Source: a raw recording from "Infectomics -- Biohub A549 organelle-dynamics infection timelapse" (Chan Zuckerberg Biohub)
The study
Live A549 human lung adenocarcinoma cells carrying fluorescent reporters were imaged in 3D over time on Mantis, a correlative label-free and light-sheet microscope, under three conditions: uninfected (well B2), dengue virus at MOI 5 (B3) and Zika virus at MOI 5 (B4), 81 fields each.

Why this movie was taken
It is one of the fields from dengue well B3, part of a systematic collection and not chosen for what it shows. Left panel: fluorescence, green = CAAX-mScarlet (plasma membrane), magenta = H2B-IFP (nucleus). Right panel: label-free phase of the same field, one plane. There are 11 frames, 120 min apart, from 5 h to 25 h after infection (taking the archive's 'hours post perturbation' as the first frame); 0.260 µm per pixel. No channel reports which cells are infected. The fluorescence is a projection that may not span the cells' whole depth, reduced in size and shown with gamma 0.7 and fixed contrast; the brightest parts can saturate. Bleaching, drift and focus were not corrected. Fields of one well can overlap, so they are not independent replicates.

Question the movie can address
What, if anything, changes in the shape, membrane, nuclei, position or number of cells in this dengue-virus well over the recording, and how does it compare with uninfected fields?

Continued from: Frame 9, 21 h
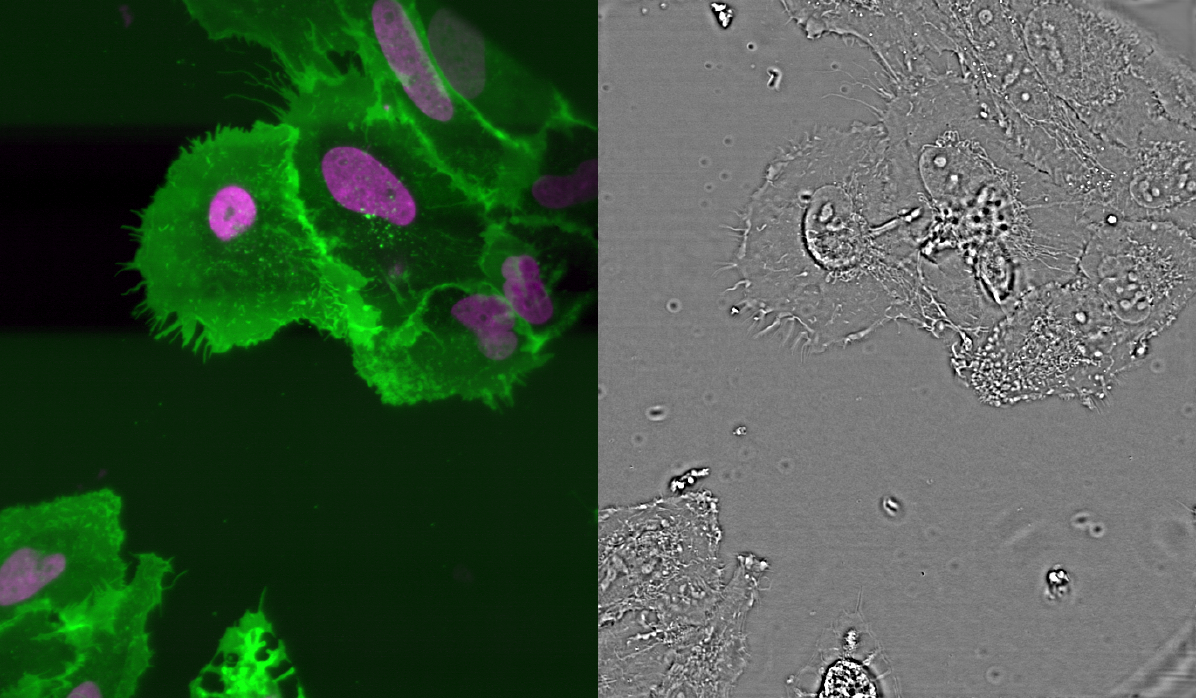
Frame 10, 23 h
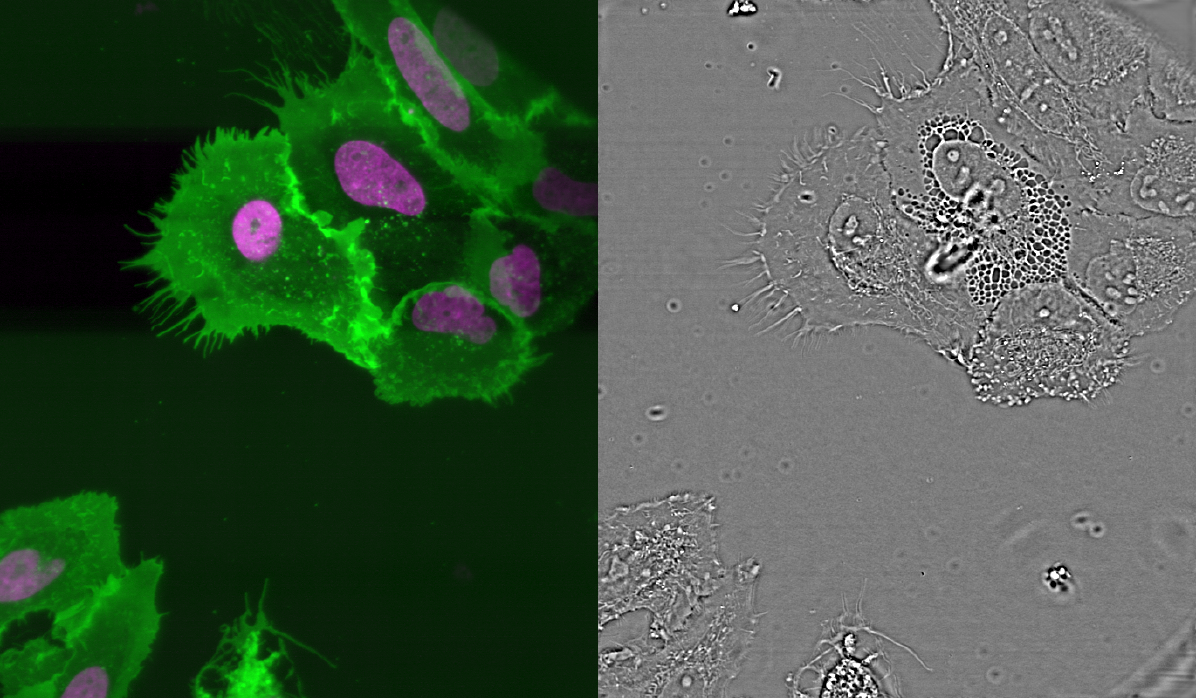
The large cell has become heavily vacuolated, the most striking cytoplasmic change so far. In phase, closely packed, polygonal, dark compartments, roughly 2 to 4 µm across, now surround its nucleus and fill the cytoplasm toward the daughters. At 21 h only a small cluster of dark-centred vesicles lay there, so what I called corpse remnant may partly have been early vacuoles. CAAX-mScarlet does not outline them, which argues against freshly internalised plasma membrane and leaves swollen ER or late endosomes and lysosomes possible. Zika, a related flavivirus, can cause ER-derived vacuolation (PMC6971992), but digestion of an engulfed corpse or imaging stress could also explain it. Another field of this dengue well has two cells with similar perinuclear vacuoles at the same time and no corpse beside them, so corpse digestion is not required; a trigger shared across the well, viral or environmental, would fit better. The refractile remnant persists among the vacuoles. The cell stays spread and joined to its neighbours, with smooth chromatin and nucleoli, so it looks stressed rather than dead.

The former spindle cell's nucleus has enlarged slightly and lost its strong phase rim, weighing against condensation. The lower-margin cell has shrunk further onto long, branched retraction fibres, strengthening the case for death. Infection status remains unknown.

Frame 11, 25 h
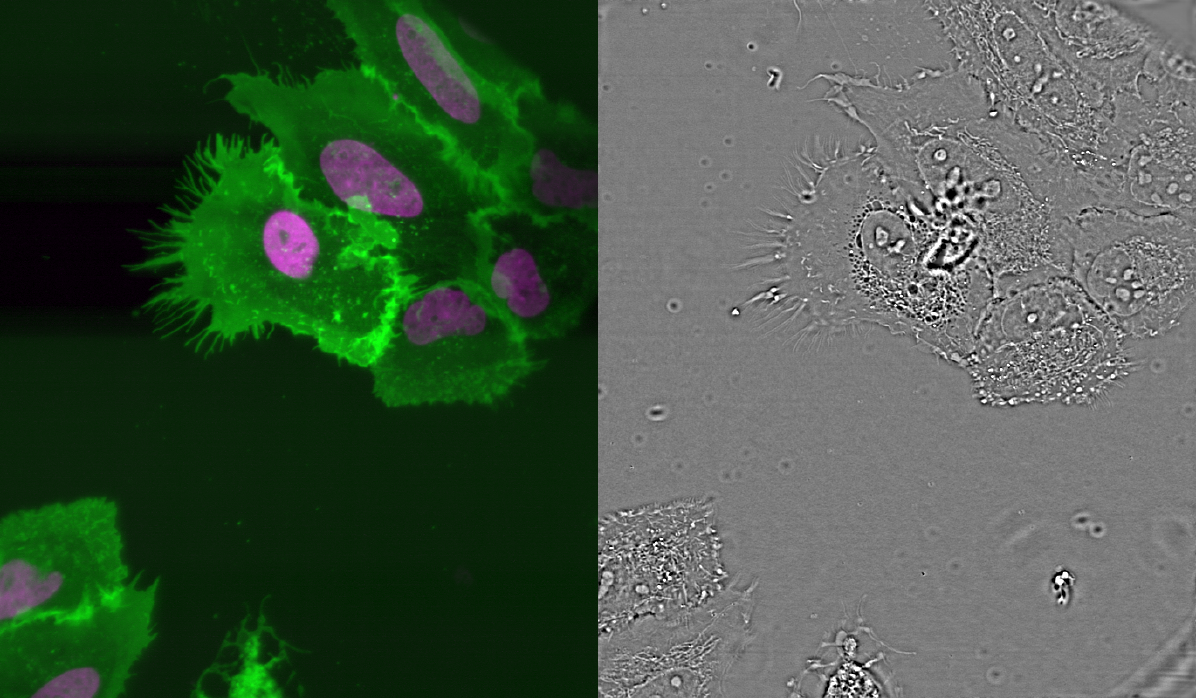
The heavy vacuolation has proved reversible in the large cell, and a finer form has appeared in its neighbour. The large cell's polygonal compartments are almost gone in phase, leaving ordinary granular cytoplasm, and its nucleus is a fuller oval, perhaps relieved of their pressure. The former spindle cell now carries a finer foam around its nucleus and toward the seam. In another field of this well, a cell vacuolated at 23 h has also cleared by now, its nucleus intact. Loss within two hours weakens my suggestion of progressive ER injury and fits transient endolysosomal or osmotic swelling better, though one focal plane could miss some vacuoles. Both cells here touch the persistent refractile remnant, but that other cell had no corpse beside it, so corpse handling is at most a local contribution.

The former spindle cell has shifted its nucleus inward and pushed ruffles over the large cell, while its free edge trails longer retraction fibres. The lower-margin cell remains collapsed, without recovery; the separate pair has closed its gap.

By 25 h this field has one probable division, two likely deaths and transient vacuolation. Three uninfected fields show division too, one blebbing collapse at 17 h of unclear outcome, and no comparable vacuolation. That leans toward a dengue-well effect on vacuoles, but without infection labelling, and with one well per condition, it is not proof.

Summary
A549 cells at a patch edge cling to the substrate and to each other while protrusion and retraction, probably actin-driven, remodel their borders. Dengue replication, if present, is invisible here. From 5 to 9 h the cells moved and exchanged contacts, and others entered at the margins. At 11 h one cell condensed its chromosomes and rounded on retraction fibres; by 13 h two nuclei and a membrane border indicated probable division.

At 15 h its neighbour collapsed into blebs with compact chromatin, probably by apoptosis, and its H2B-IFP had largely vanished by 17 h, though a speck lay over the corpse remnant at 21 h. The large cell moved bodily into the vacated site, its nucleus advancing about 12 µm in each interval from 15 to 19 h, and sealed against the former spindle cell by 21 h. The lower-margin cell collapsed at 17 h and never recovered, so it probably died too. At 23 h the large cell filled with vacuoles; by 25 h it had mostly cleared them, while a finer foam surrounded the former spindle cell's nucleus. Most other cells stayed spread with intact nuclei.

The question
The movie shows changing shapes, borders and positions throughout, one probable division (11 to 13 h), two likely deaths (15 and 17 h onward) and late vacuolation (23 to 25 h). Nuclei deformed reversibly, without field-wide condensation. Cell number cannot be followed reliably, because cells cross the margins; the separate cell's companion at 17 h probably moved in.

Three uninfected fields also show active migration, lobed nuclei and division, so none of these is specific to dengue. They contain one blebbing collapse, at 17 h, whose outcome is unclear. Of two other dengue fields, one has several blebbing or refractile dying cells from 17 h, most by 25 h, and the other few. Packed vacuoles appear in this field and one other dengue field, both at 23 h, and in no uninfected field. Death and vacuolation therefore lean toward the dengue well. But counts are small, each condition is one well, and no channel marks infection; in another study, A549 cells at this dose showed no obvious morphological change even at 28 h (PMC3966871).

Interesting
1. Vacuolation was strong but transient, and appeared at the same time in another field of this well without a corpse nearby. That weighs against corpse digestion as the general cause and fits a virus-linked response or a well-wide disturbance such as osmotic stress. I am confident that vacuoles appeared, less so that they cleared fully, since phase covers one plane. Lysosome and ER markers, dengue antigen staining, phase stacks and replicate wells would separate these.

2. The large cell occupied the dying cell's site while the refractile remnant persisted for about ten hours. This could be gap closure, engulfment or both; the move is clear, engulfment a guess. 3D membrane imaging with a pH-sensitive corpse label would test it.

3. The mitotic cell's retraction fibres covered ground that its outer daughter later occupied. Retraction fibres guide respreading in other cultured cells (PMC7614879), so this fits, but guidance was not seen here. Minute-scale imaging with an integrin reporter, plus laser-cutting of fibres, would test it.

